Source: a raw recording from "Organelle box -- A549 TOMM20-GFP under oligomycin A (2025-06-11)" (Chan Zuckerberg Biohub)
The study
Live, uninfected A549 human lung adenocarcinoma cells, endogenously GFP-tagged at TOMM20 (mitochondrial outer membrane), received oligomycin A (0.5 or 5 µM), which blocks mitochondrial ATP synthase, or DMSO vehicle, 3 h or 21 h before the first frame. Six wells, one per condition, nine fields each.

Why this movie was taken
It is one field of well 04, the DMSO control for the 3 h oligomycin wells. The collection allows comparison of drug, dose and treatment time; nobody chose this field for an event. Top left: TOMM20-GFP. Top right: brightfield, one plane. Bottom left: nuclear stain. Bottom right: merge, GFP green, nuclear stain magenta. Spinning-disk confocal; 0.349 µm per pixel. Only 3 frames, at 3, 4 and 5 h after DMSO, so cells can move, divide or detach unseen between frames. GFP is a maximum projection that may not span the cells' whole depth. Fluorescence is reduced in size and shown at gamma 0.7 with fixed contrast; the brightest parts can saturate. Bleaching, drift and focus are uncorrected. Fields of one well may overlap and are not independent replicates.

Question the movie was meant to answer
In vehicle-treated cells, do the shape, distribution or brightness of TOMM20-labelled mitochondria, or the cells and nuclei, change between 3 and 5 h?

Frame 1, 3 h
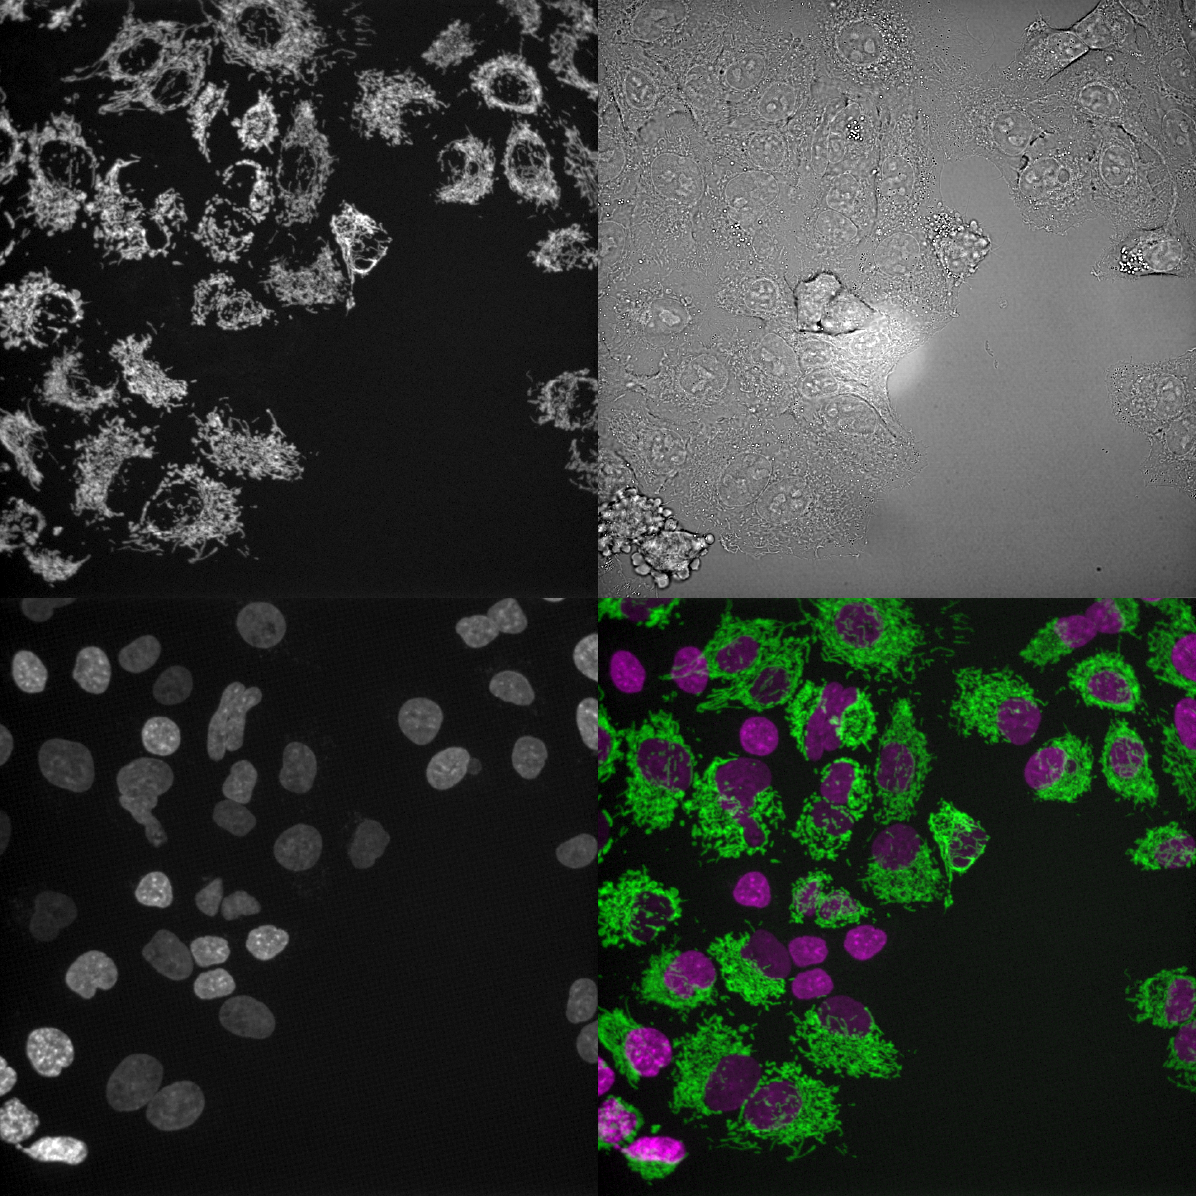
These A549 lung adenocarcinoma cells carry GFP on TOMM20, a receptor of the outer-membrane complex that imports nuclear-encoded proteins, so the signal outlines mitochondria but does not measure their ATP output or membrane potential. Mitochondria normally keep dividing, fusing and moving along microtubules. Oligomycin stops proton flow through ATP synthase, and in other cells this can remodel the network. This well received only vehicle, so it shows how much the cells change without the drug.

At 3 h most cells are spread and attached, in a loose sheet bordering open substrate. Their mitochondria form dense networks of tubules and short rods around the nucleus, thinning into separate threads at the periphery, with more fragmented-looking networks in some cells. Several nuclei have almost no TOMM20-GFP around them, probably because those cells are unedited or express little tag.

The population is already uneven. Two small, adjoining rounded cells near the centre are probably recent daughters. Some nuclei are lobed, and one has a small satellite resembling a micronucleus. A contracted, granular cell at the sheet's edge holds bright, bundled TOMM20 signal. Two blebbing cells in one corner have bright nuclei joined by a thin strand of nuclear stain, probably a chromatin bridge; their nuclei are not in fragments, so a troubled division is as plausible as dying. Such stress therefore occurs without oligomycin.

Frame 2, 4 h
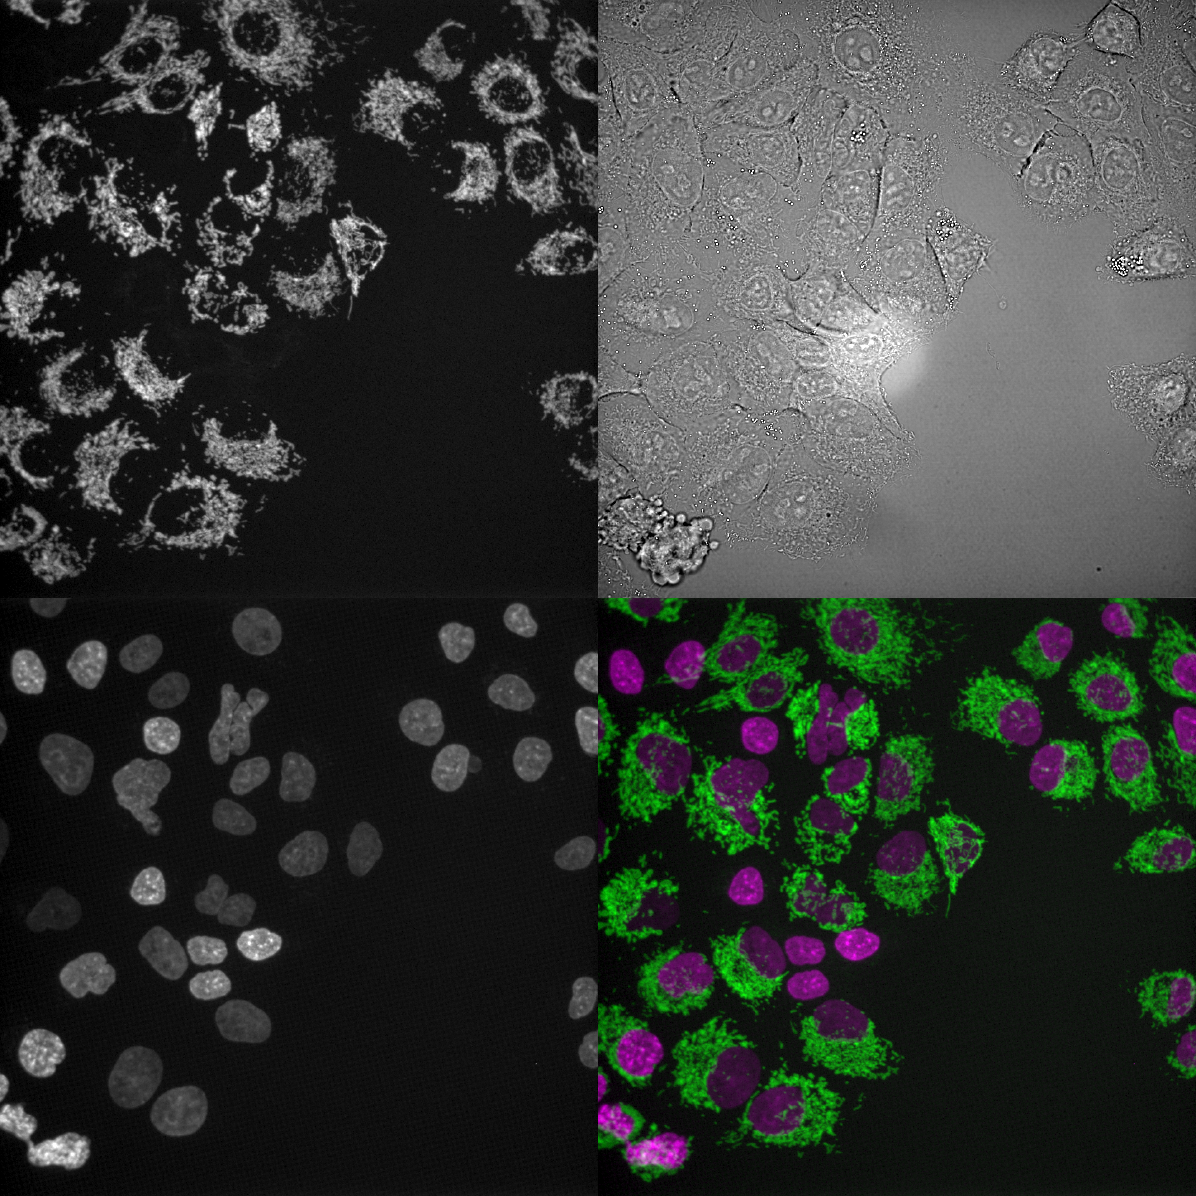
The two rounded cells near the centre have re-spread: their bodies have flattened, their mitochondria form a looser network around the two nuclei, and the nuclei, still side by side, have enlarged by roughly 10-15%. This strengthens the reading of recent daughters, which typically rebuild adhesions, redistribute mitochondria along microtubules and expand their nuclei after division.

Other cells also move and change shape. Two abutting cells in the group across the open substrate have drawn apart and become more compact, with a thin strand stretched between them. The contracted cell at the sheet's edge has survived and flattened slightly, with a smoother nucleus and its bundled TOMM20 signal intact, so its stress was not promptly lethal. The corner cells are still blebbing, and their nuclei remain whole and joined by the strand of stain. The satellite nucleus persists.

In many cells fewer mitochondria cross the nucleus, leaving crescents beside it, and connected mitochondrial pieces are on average about 15% shorter. Ongoing motility and fission could do this, but so could a shift in the imaged depth. Total TOMM20-GFP falls by about 14%, mostly because mitochondria cover less area and partly because they are dimmer. Bleaching could add to this, so it need not mean less TOMM20. There is no general network collapse under vehicle.

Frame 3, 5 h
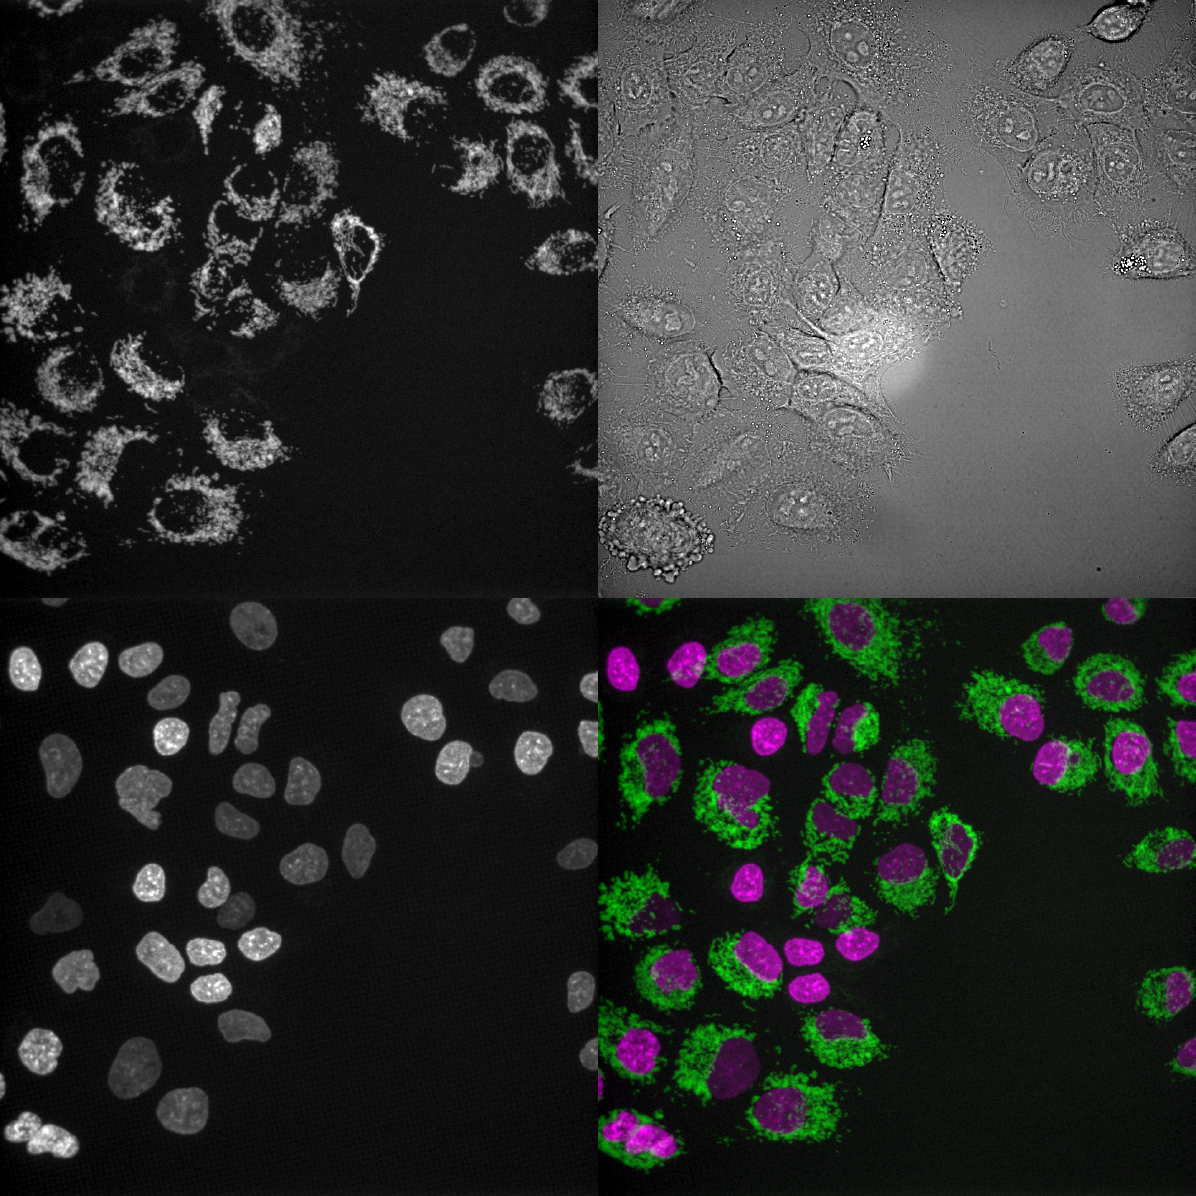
Under vehicle, the cells keep remodelling without converging on one mitochondrial phenotype. The presumed daughters have not moved apart, as their nuclei stay about 10 µm apart, centre to centre, but a boundary now separates the cells and each nucleus has a more distinct TOMM20-labelled network. The contracted edge cell has flattened more, and its mitochondria now mostly ring the nucleus, with a few threads still crossing. Two elongated nuclei in the upper cluster, touching at 4 h, are now clearly apart. Several other cells pull in their margins, leaving retraction fibres on the substrate.

The two corner bodies now appear as one flatter, bleb-fringed body, with an organised mitochondrial network around both touching nuclei. After the bridge seen earlier, a reversed division is possible; DNA trapped in the furrow can end in a binucleate cell in other lines [PMC5192180]. Overlap could look the same.

Nearly all nuclei take on more stain without shrinking, typically 1.4-fold, but one presumed daughter rises almost threefold and its sibling not at all. Uneven dye uptake or efflux is likelier than DNA replication or condensation; A549 cells have working ABCG2, which exports Hoechst dye [PMC4633241].

Some networks look more punctate, through fission or a focal shift. Total TOMM20-GFP is now about 30% below its 3 h level, mainly because mitochondria cover less area, without population-wide collapse.

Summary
TOMM20-GFP marks the mitochondrial outer membrane, so it reports where mitochondria are and how they are shaped, not how much ATP they make. In these vehicle-treated A549 cells, networks were reshaped while cells moved, spread or retracted. At 3 h most cells held dense tubules and rods that often crossed the nucleus and sent threads outward. Two rounded, adjoining cells, probably recent daughters, had re-spread by 4 h with larger nuclei, and by 5 h a boundary lay between them and each nucleus had a more distinct network. A contracted edge cell with bundled mitochondria flattened steadily, and its mitochondria mostly ringed the nucleus at 5 h. From 4 h, many cells lost mitochondria across the nucleus, leaving crescents or rings, and mitochondrial pieces became shorter. Fission and transport could do this, as could a shift in imaged depth. Total TOMM20-GFP fell by about 30%. Nearly all nuclei took on more stain between 4 and 5 h. Two blebbing corner cells, their nuclei joined by a thin strand, became one flatter body by 5 h.

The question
The movie answers partly. All three features change. Cells and nuclei: the presumed daughters re-spread (3 to 4 h), the edge cell flattens, some cells retract by 5 h, and nuclei brighten (4 to 5 h). Mitochondrial distribution and shape: fewer mitochondria lie over nuclei from 4 h, and connected pieces are about 15% shorter at 4 h and 18% at 5 h. Blurring or dimming the 3 h image does not reproduce the shortening, so it is not simple defocus, but a different depth remains possible. Brightness: total TOMM20-GFP falls 14% by 4 h and 30% by 5 h, mostly through smaller mitochondrial area, with about 10% dimming; bleaching may contribute. Two other fields of this well, and one field given vehicle 21 h earlier, show the same trends from first to last frame, so they follow the imaging session rather than time after DMSO. Light exposure or changing culture conditions could be responsible, and three frames cannot separate these. Thus modest fragmentation, perinuclear clustering or GFP loss in the drug wells would not alone indicate oligomycin.

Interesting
First, nuclei brighten without shrinking, very unevenly: one presumed daughter almost threefold, its neighbour not at all. Siblings may differ in dye uptake or export. The brightening is clear and recurs in the other vehicle fields, its cause unsure; test with an ABCG2 inhibitor and a fluorescent-protein histone marker.

Second, several cells with little TOMM20-GFP have small, bright nuclei, and very faint networks are just visible near some of them, clearest at 5 h. They may be weakly tagged or unedited cells with a different dye-handling state. In this field nuclei with less GFP around them are brighter at every time, but other vehicle fields show this weakly or not at all, so the link is tentative. Genotype sorted populations, immunostain total TOMM20 and compare nuclear intensity per cell.

Third, the corner cells look like two blebbing bodies with bridged nuclei at 3 and 4 h, but like one flattened, bleb-fringed body with touching nuclei at 5 h. A division that failed and reversed would explain the bridge and the joining; overlap or engulfment are alternatives, and my confidence is moderate at best. Faster z-stacks with membrane and histone markers and a caspase reporter would distinguish these and test survival.

